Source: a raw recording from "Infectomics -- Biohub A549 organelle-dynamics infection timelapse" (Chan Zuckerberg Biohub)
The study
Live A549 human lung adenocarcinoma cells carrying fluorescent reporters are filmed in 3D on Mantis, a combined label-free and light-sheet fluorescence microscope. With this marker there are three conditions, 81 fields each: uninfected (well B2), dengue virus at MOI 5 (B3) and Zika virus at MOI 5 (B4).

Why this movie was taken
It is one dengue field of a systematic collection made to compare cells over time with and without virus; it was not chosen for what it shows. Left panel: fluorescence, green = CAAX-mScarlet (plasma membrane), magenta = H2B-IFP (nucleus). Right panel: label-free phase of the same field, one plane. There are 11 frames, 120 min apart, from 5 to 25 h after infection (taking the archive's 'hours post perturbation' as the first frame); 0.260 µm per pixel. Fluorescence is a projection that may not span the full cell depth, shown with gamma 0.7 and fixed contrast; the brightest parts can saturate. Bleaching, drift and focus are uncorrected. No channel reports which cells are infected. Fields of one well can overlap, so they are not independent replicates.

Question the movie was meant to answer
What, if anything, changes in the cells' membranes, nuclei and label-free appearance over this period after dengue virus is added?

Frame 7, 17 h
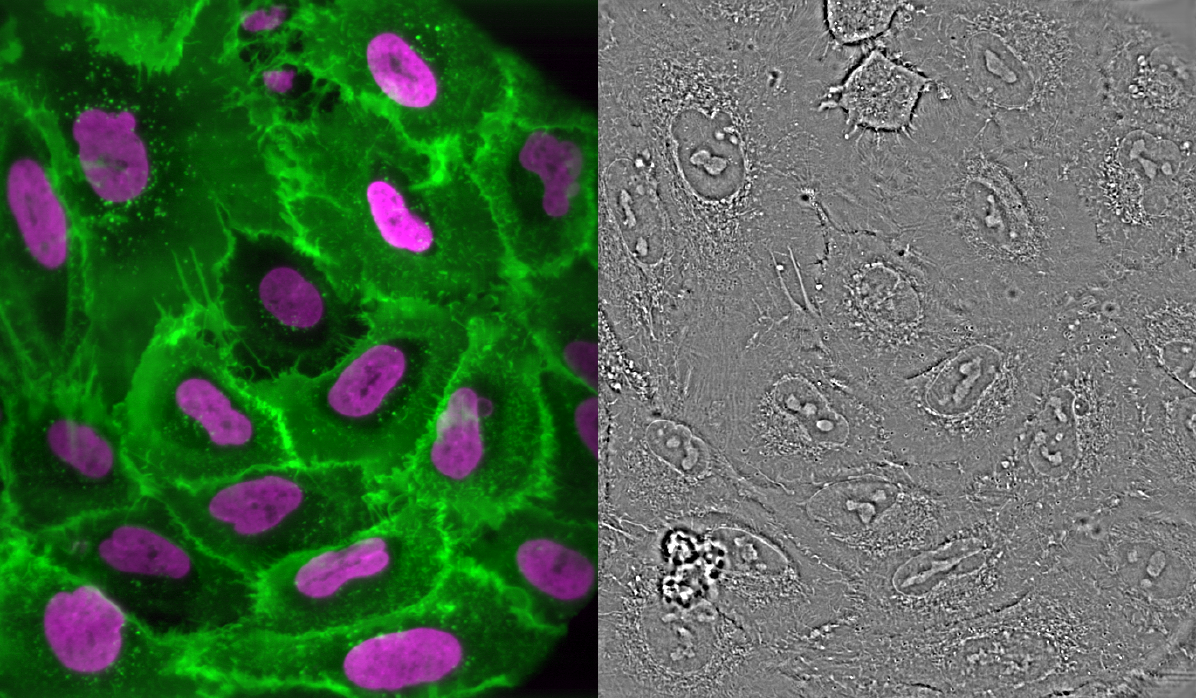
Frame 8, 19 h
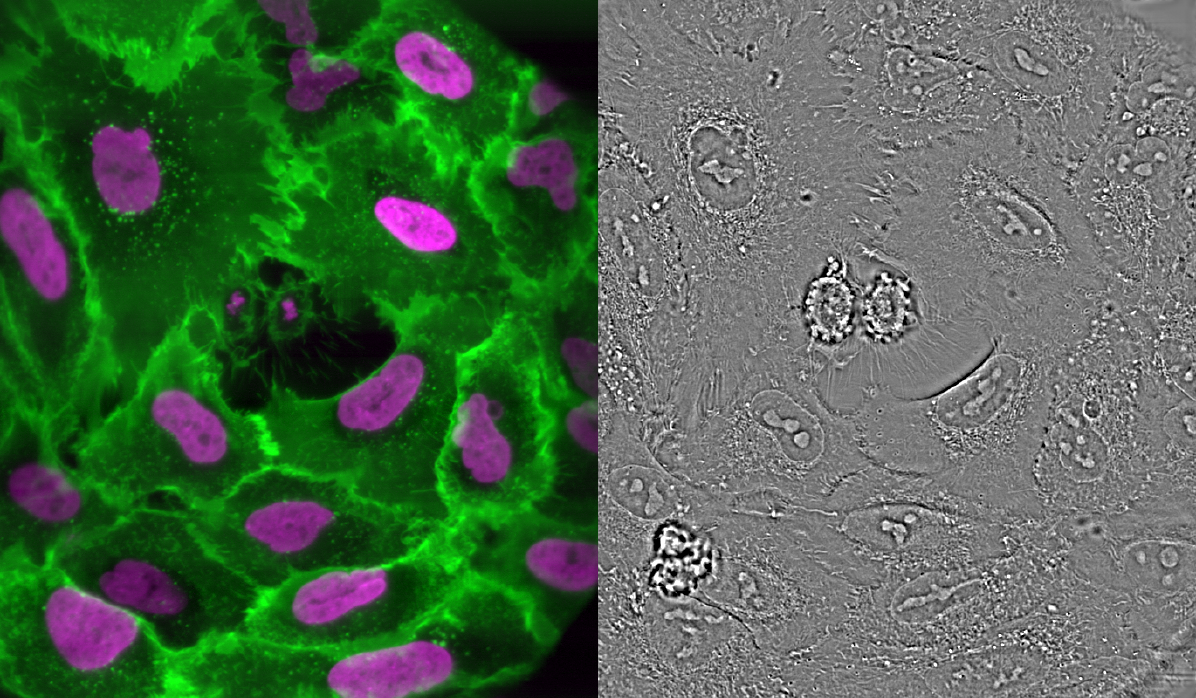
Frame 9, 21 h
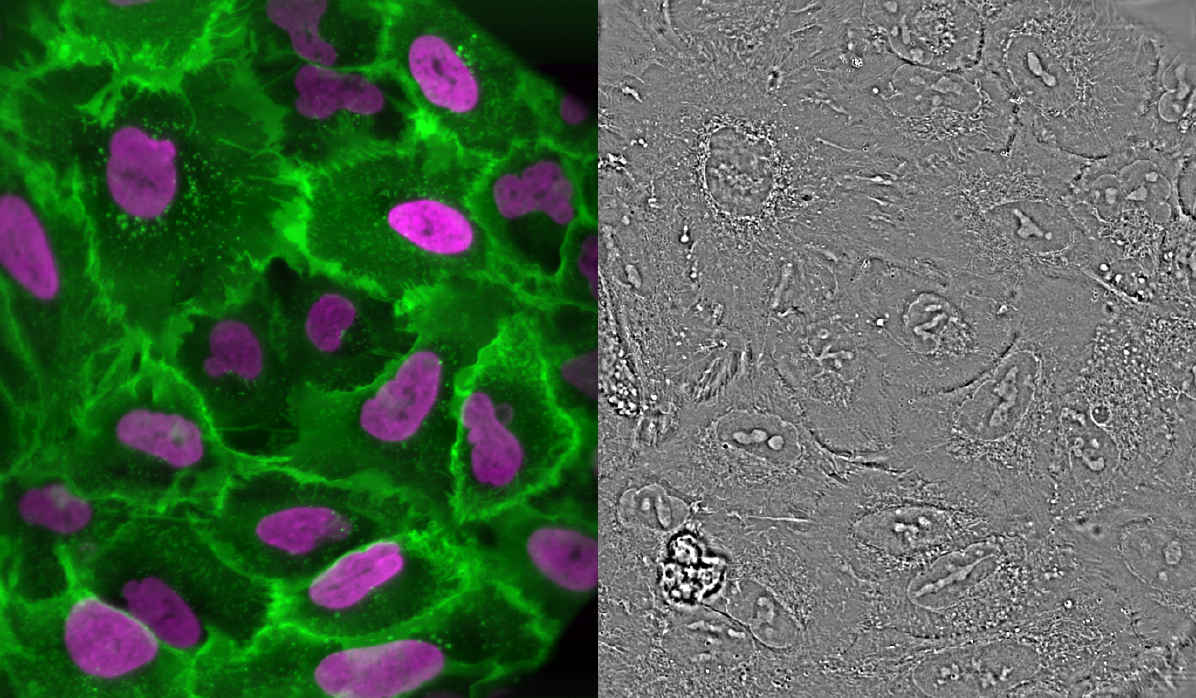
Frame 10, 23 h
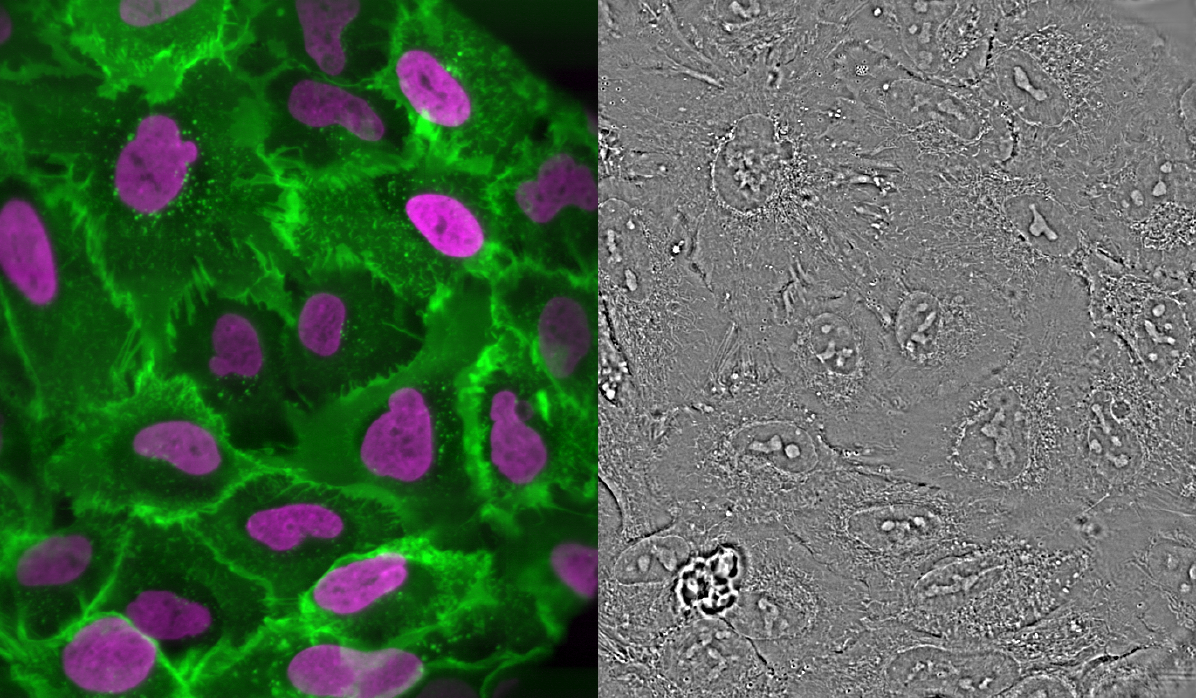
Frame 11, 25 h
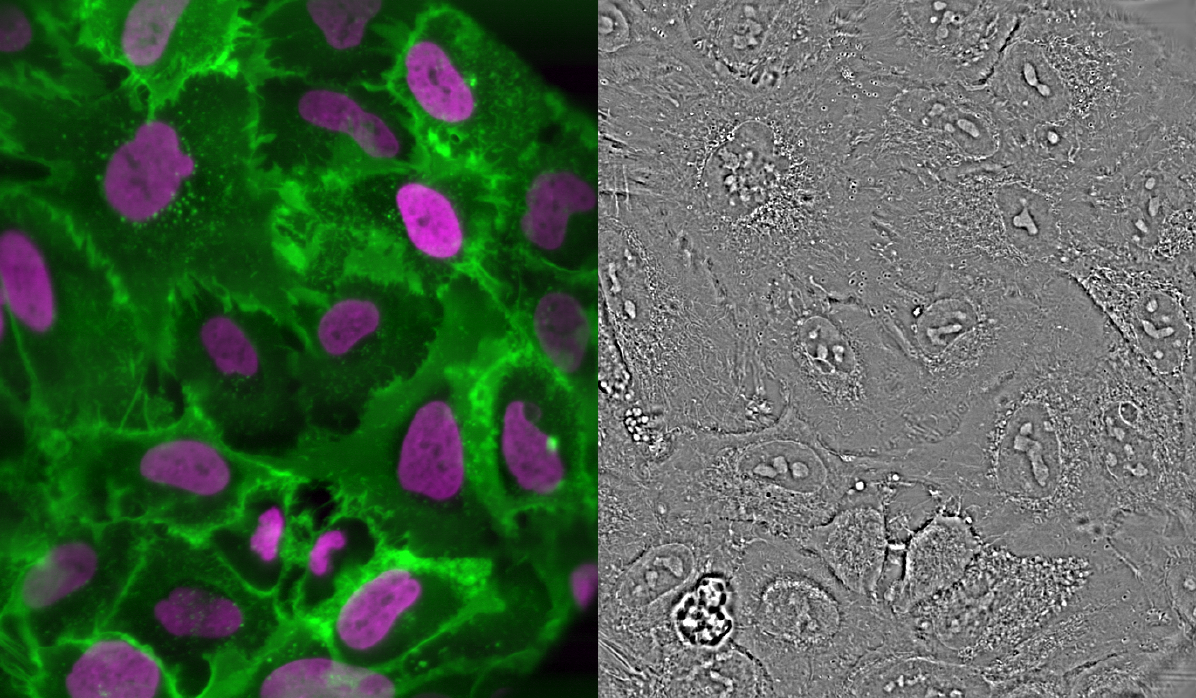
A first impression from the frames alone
One interphase cell's large nucleolus breaks into many small bodies and does not re-form. Seen: the nucleolus is a large, stable body from 5 to 19 h. At 21, 23 and 25 h it is replaced by many small bodies, and the H2B-poor hole becomes irregular and then splits into slits. The cell stays spread, its chromatin does not condense, and neighbouring nucleoli stay compact. Known: nucleoli disperse at mitotic entry or when ribosomal RNA synthesis is disturbed, and flavivirus capsid proteins can enter nucleoli. Inference: four hours without condensation or rounding fits nucleolar stress or altered transcription better than prophase. It could be a single-cell readout of late infection, but one cell with no infection marker cannot show that.

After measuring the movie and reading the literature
One cell's nucleolus appears to break up
In one flat cell filmed after dengue virus was added, a large nucleolus appears as many small bodies for the last 4 hours in a single optical plane; break-up also occurs in some dividing or prophase-like cells, including two in the uninfected well, and neither the cause nor any link to infection was tested.

The tests that would settle this cannot be run here: there is one phase plane, no infection marker, no nucleolar stain and no frame after 25 h. What follows is one cell's appearance; its cause is untested.

A nucleolus is where a cell makes ribosomes. It comes apart at mitosis and can be disrupted by stress or some viruses. In the displayed phase plane one large nucleolus persists from 5 to 17 h, frays at 19 h, and appears as 12-15 small bodies at 21-25 h, against 3-9 before. Neighbouring nucleoli stay sharp. By a strict rule this happens in 1 of 7 eligible tracks here, 0 of 3 in another dengue field, 1 of 2 in Zika and 0 of 6 uninfected.

The H2B claim is weaker. The H2B-poor territory keeps its area (470 px at 19 h, 550 px at 25 h), stays connected at the main threshold and was two-lobed earlier. The late bodies match it less well than at 9-17 h, but the match was equally poor at 5 h, the count of bodies near it does not change clearly, and its spread rises slightly. A single phase plane could turn an off-plane nucleolus or overlying granules into 'fragments', and the H2B projection could hide small nucleoli. Either could have produced part of the finding.

The first reader argued that four hours without condensation is too long for prophase. A neighbour weakens this: broken at 13-15 h, chromatin uncondensed at 17 h, divided at 19 h. But that is 1 of 3 divisions I could assess, in the dengue well. An uninfected cell broke up less than 4 h before its daughters appeared, and another main-movie cell had compact nucleoli 2 h before dividing. A second uninfected cell broke up with prophase-like chromatin and was still undivided and multi-bodied two hours later. The target nucleus grows and its integrated H2B rises late, but another nucleus does the same without comparable break-up.

The Zika cell is the strongest second case: broken from 15 to 25 h while its nucleus doubles in area. A virus-linked delay is therefore not excluded, but 2 of 12 exposed tracks against 0 of 6 uninfected is no evidence of a difference.

The record has no paper and nothing on nucleoli. The nearest opened paper reports Zika-associated nucleolar disruption in neural cells; another places nucleolar remodelling in earliest prophase, within minutes. What is left as new is a live single-cell time course.

Conclusion: seen, a single-cell change in one plane; cell-cycle-linked loosening is the leading reading (about 40%), with optical section, virus-independent stress and infection all open.

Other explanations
Optical section or overlying granules as the main cause, about 25%. For: one phase plane; the H2B-poor territory stays connected and no smaller; at 25 h granules cover the lower-right nuclear edge; at 21 h the outline loses the upper lobes. Against: frayed intermediate at 19 h, three consecutive frames, small increase in hole spread, neighbours in focus; the H2B mismatch test is weak.
Infection-caused nucleolar stress or altered transcription, about 15%. For: the only two strict events are in virus-exposed wells (2 of 12 eligible tracks, against 0 of 6 uninfected); the Zika cell stays broken from 15 to 25 h while its nucleus grows from 3,012 to 6,483 px and its hole fades. Against: 2 of 12 against 0 of 6 is no evidence of a difference; 0 of 3 in the other dengue field; no infection marker; shorter break-up in uninfected cells.
Virus-independent stress (light, growth, polyploidy), about 20%. For: multi-body nuclei occur in uninfected wells, some of them lobed or merged segmentations. Against: no direct evidence; 0 of 6 uninfected tracks meet the strict rule.
Whole-field defocus, repeated frames or display scaling: not supported.

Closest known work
Nearest opened: PMC5709411 (selected passages): Zika infection or capsid disrupts the nucleolus (NPM1 staining). Same: flavivirus and nucleolar disruption. Differs: neural cells, fixed staining with an infection marker, limited effect of capsid in proliferating cells. Left as new: only a live label-free time course of one A549 cell per virus, infection status unknown.
PMC8823707 (selected passages): nucleolar proteins leave chromatin in earliest prophase without a stress response; visible nucleolar change comes in late prophase/prometaphase. Same: nucleolar remodelling at mitotic entry. Differs: chicken DT40, minutes after CDK1 release. Its timing speaks against ordinary prophase lasting 4 h.
PMC11962124 (abstract in search only; not opened): PLK1-inhibited cells linger for hours in a prophase-like state; analogy only.
PMC5165206 (abstract only; not opened): Schmallenberg virus NSs disorganises nucleoli.

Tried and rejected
Whole-field defocus: rejected, neighbours sharp. Body count alone as a virus effect: rejected, uninfected nuclei reach 12-21 bodies in some frames, some being lobed or merged segmentations. Phase-to-H2B correlation as a registration test: weak (best r -0.15 to -0.32), not relied on. Bodies-near-hole count: does not separate before from after. Large lower-right nucleus in the main movie: its two nucleoli lose definition at 13-17 h; suggestive only, not counted. Rate comparison between wells: dropped, too few eligible tracks. An earlier draft called the stress reading 'not supported' at 50% for the cell-cycle reading; narrowed after recounting the divisions.

